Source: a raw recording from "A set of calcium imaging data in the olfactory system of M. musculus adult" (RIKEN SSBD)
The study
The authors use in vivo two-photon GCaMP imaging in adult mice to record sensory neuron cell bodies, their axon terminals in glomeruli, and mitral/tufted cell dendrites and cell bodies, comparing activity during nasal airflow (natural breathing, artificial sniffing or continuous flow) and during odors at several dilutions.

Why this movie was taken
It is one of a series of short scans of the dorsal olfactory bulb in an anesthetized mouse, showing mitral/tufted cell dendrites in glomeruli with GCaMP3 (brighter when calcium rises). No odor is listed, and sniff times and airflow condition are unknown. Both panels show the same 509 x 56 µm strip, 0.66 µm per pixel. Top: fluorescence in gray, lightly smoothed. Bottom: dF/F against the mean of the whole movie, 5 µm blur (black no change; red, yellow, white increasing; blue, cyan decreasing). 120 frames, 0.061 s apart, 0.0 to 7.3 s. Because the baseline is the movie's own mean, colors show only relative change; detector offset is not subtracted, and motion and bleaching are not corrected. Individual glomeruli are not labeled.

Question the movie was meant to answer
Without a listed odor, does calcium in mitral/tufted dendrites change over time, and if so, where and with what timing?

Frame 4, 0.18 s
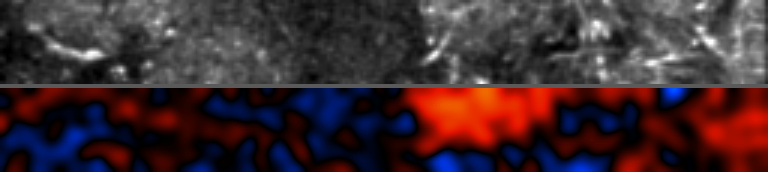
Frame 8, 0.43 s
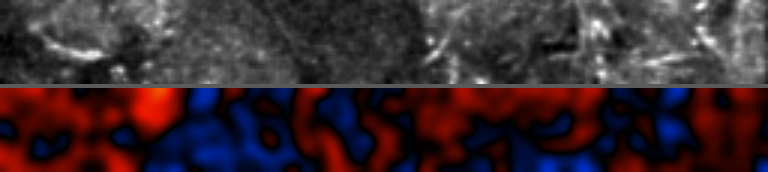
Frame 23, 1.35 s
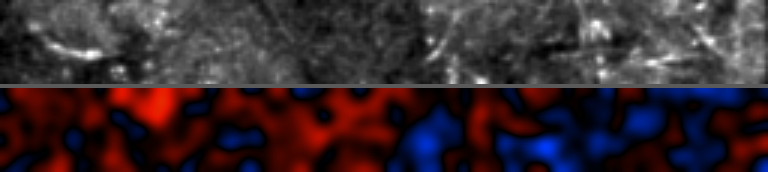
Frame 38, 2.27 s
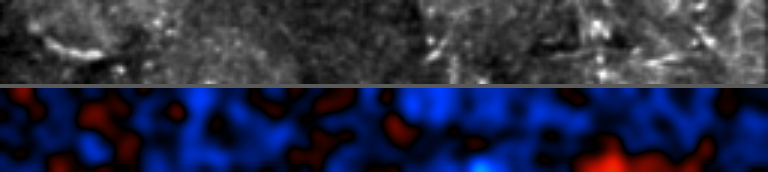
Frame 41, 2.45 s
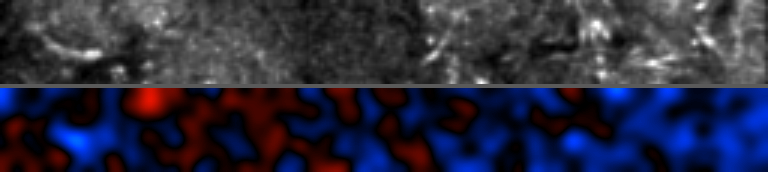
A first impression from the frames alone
Steady odor-free beat near 2.8 Hz in dendritic calcium, bounded by tissue borders. Seen: the compartment rises and falls about twenty times from 0.25 to 7.05 s, roughly every 0.35 s, with no clear missing beat, and neuropil across the dim territory keeps the same time. The low at 4.05 s and the high at 5.21 s both stop at the dim territory's edge, so a uniform detector change does not explain them. Known: mitral and tufted cells can follow breathing without odor, and 2 to 4 Hz is a normal breathing rate under anesthesia [PMC7378796]. Inference: breath-paced sensory glutamate volleys shared by sister cells. Breathing-linked focal motion has no tissue border of its own, but could change brightness differently in bright and dim tissue, so it is not excluded.

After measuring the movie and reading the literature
Breathing-rate calcium beat in olfactory bulb glomeruli
With no odor listed, patches of output-cell dendrites in the anesthetized mouse's olfactory bulb brighten and dim almost three times a second, probably paced by breathing, which was not recorded, and this kind of rhythm is already known.

What cannot be tested comes first: no breath signal, blocked nostril or calcium-independent channel accompanies these movies, so the cause of the rhythm is inferred.

The rhythm itself is real. In the first reader's compartment, 20 peaks arrive 0.36 s apart with none skipped, and one 2.82 Hz line dominates it, the fine neuropil and the patch by the puncta. It is in the gray panel too. All four movies beat at 2.74-2.88 Hz, and 21 of 25 regions exceed a noise null; dark tissue in movie 85 does not.

In movie 40 the beat climbs from about 1% in the dim territory to over 4% within some 20 um and falls on the far side although the tissue brightens. The border is not universal: the dim territory beats weakly, and very dark tissue in movie 57 beats at 2.6%. Nor is timing identical. The compartment leads the neuropil by 22-46 ms in three of four row bands, but not in the lowest. Movie 31 is cleaner: three adjacent domains peak in sequence, 46-55 and 59-80 ms apart, in every row band.

Motion is the serious rival. A sideways wobble at the same rate exists in every movie but is about 0.02 um and predicts changes at least ten times too small. Focus is less settled: a blur measure beats in movies 40 and 31, but not in 85 or 57. Diffuse calcium glow could itself change that measure. One movement can only brighten regions together or oppositely; movie 31 breaks that rule, with 30-32% of beat variance outside a single mode, while movie 85 nearly obeys it and there follows brightness. So a motion or focus share in movie 40 is not excluded.

I favor breath-paced neural activity patterned by tissue domain, about 83%, because the rate repeats, two movies beat without a beating blur measure, and graded delays in movie 31 defy a single movement. Row delays agree in direction with scanning in 13 of 14 regions, though not in the compartment itself. Glutamate, sister-cell sharing, airflow against odor and peripheral against central drive are untested.

None of this is new. The nearest paper opened, PMC7378796, describes odor-free breath locking of sensory and projection neurons. It credits sniff-locked calcium averages to Iwata 2017, the probable source, which I could not open. Clean-air responses were rare in cell bodies under slow artificial inhalation. Only the exact delays between domains remain, and these are probably covered by the source study.

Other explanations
1. Breathing-linked motion or focus as main cause, about 12%. FOR: lateral wobble at the beat in 4 of 4 movies, 0.09-0.13 displayed px, 0.02-0.03 um. A blur proxy (synthetic 1 px blur read as 0.91-0.98) has beat power 13.8 times neighbors in movie 40 and 5.7 in movie 31, but 0.8 and 1.0 in 85 and 57; diffuse calcium change can also alter this proxy, so it is ambiguous. Vertical motion has a modest beat in movie 31 (7.5) and locally in 40's compartment (2.8). In movie 85 the beat is nearly one in/antiphase mode (minor-mode share 4-8%) and follows brightness (r=0.76); these fit motion or gain better than independent domains do. AGAINST: lateral wobble predicts 99th percentile 0.3-0.5% against 4.5-6.0% observed, map correlation -0.20 to 0.18. One mode fails in movie 31 (minor-mode share 30-32% after noise and scan-delay correction); 14-20% in 40 and 57. Two movies beat without a beating blur proxy.
2. Whole-frame flicker or gain, about 1%: 4 of 25 regions do not exceed the null and domains differ in phase.
3. Heartbeat or vessel pulsation, about 4%: normally faster under anesthesia (established knowledge); aliasing not excluded.
4. Central breath-paced input or external tufted theta bursting as main route, about 20%.
5. Residual ambient odor instead of mechanosensation: untested.
Rivals 4 and 5 are alternatives within the neural reading.

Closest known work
Nearest opened: PMC7378796 (passages). Same: odor-free air movement locks OSN and mitral/tufted activity to breathing, including in calcium imaging. Differs: GCaMP6f and patch with recorded airflow, single cells. Left as new: only the exact lags between domains here.
Iwata et al. 2017 (no PMC id found, not opened): by its citations the same phenomenon, probably these data.
PMC6597857 (passages): clean-air inhalation responses in 9.5% of superficial tufted and 0% of mitral cells. Same inhalation linkage; differs in rarity, 0.25 Hz artificial inhalation, cell bodies.
PMC13116878 (passages): glomerulus-specific basal activity lowered by nostril plug and by anesthesia. Differs: steady level, not rhythm.
PMC5179112 (passages): states odor-free bulb activity synchronizes with respiration.

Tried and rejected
- Noise: rejected in 21 of 25 regions.
- Display/color artefact: rejected, gray agrees.
- Uniform gain: rejected for movies 40, 31 and 57; movie 85 is less clear.
- Lateral motion as cause: at least ten times too small.
- Focus as cause: not rejected in movies 40 and 31.
- Exact synchrony: rejected for the upper three row bands.
- Common-phase test for locking: weak, because the filtered-noise null reaches 0.66; the right edge at 0.60 fails it.
- Processing: the 5 um blur widens borders and correlates neighboring rows; the whole-movie baseline and my slow-trend filter cannot make a narrow 2.8 Hz line, which is already visible in unfiltered traces. Detector offset alters percent amplitudes, not timing. If the true frame interval differs from the stated 0.061 s (the record says most strips run near 28 Hz), the frequency scales with it.

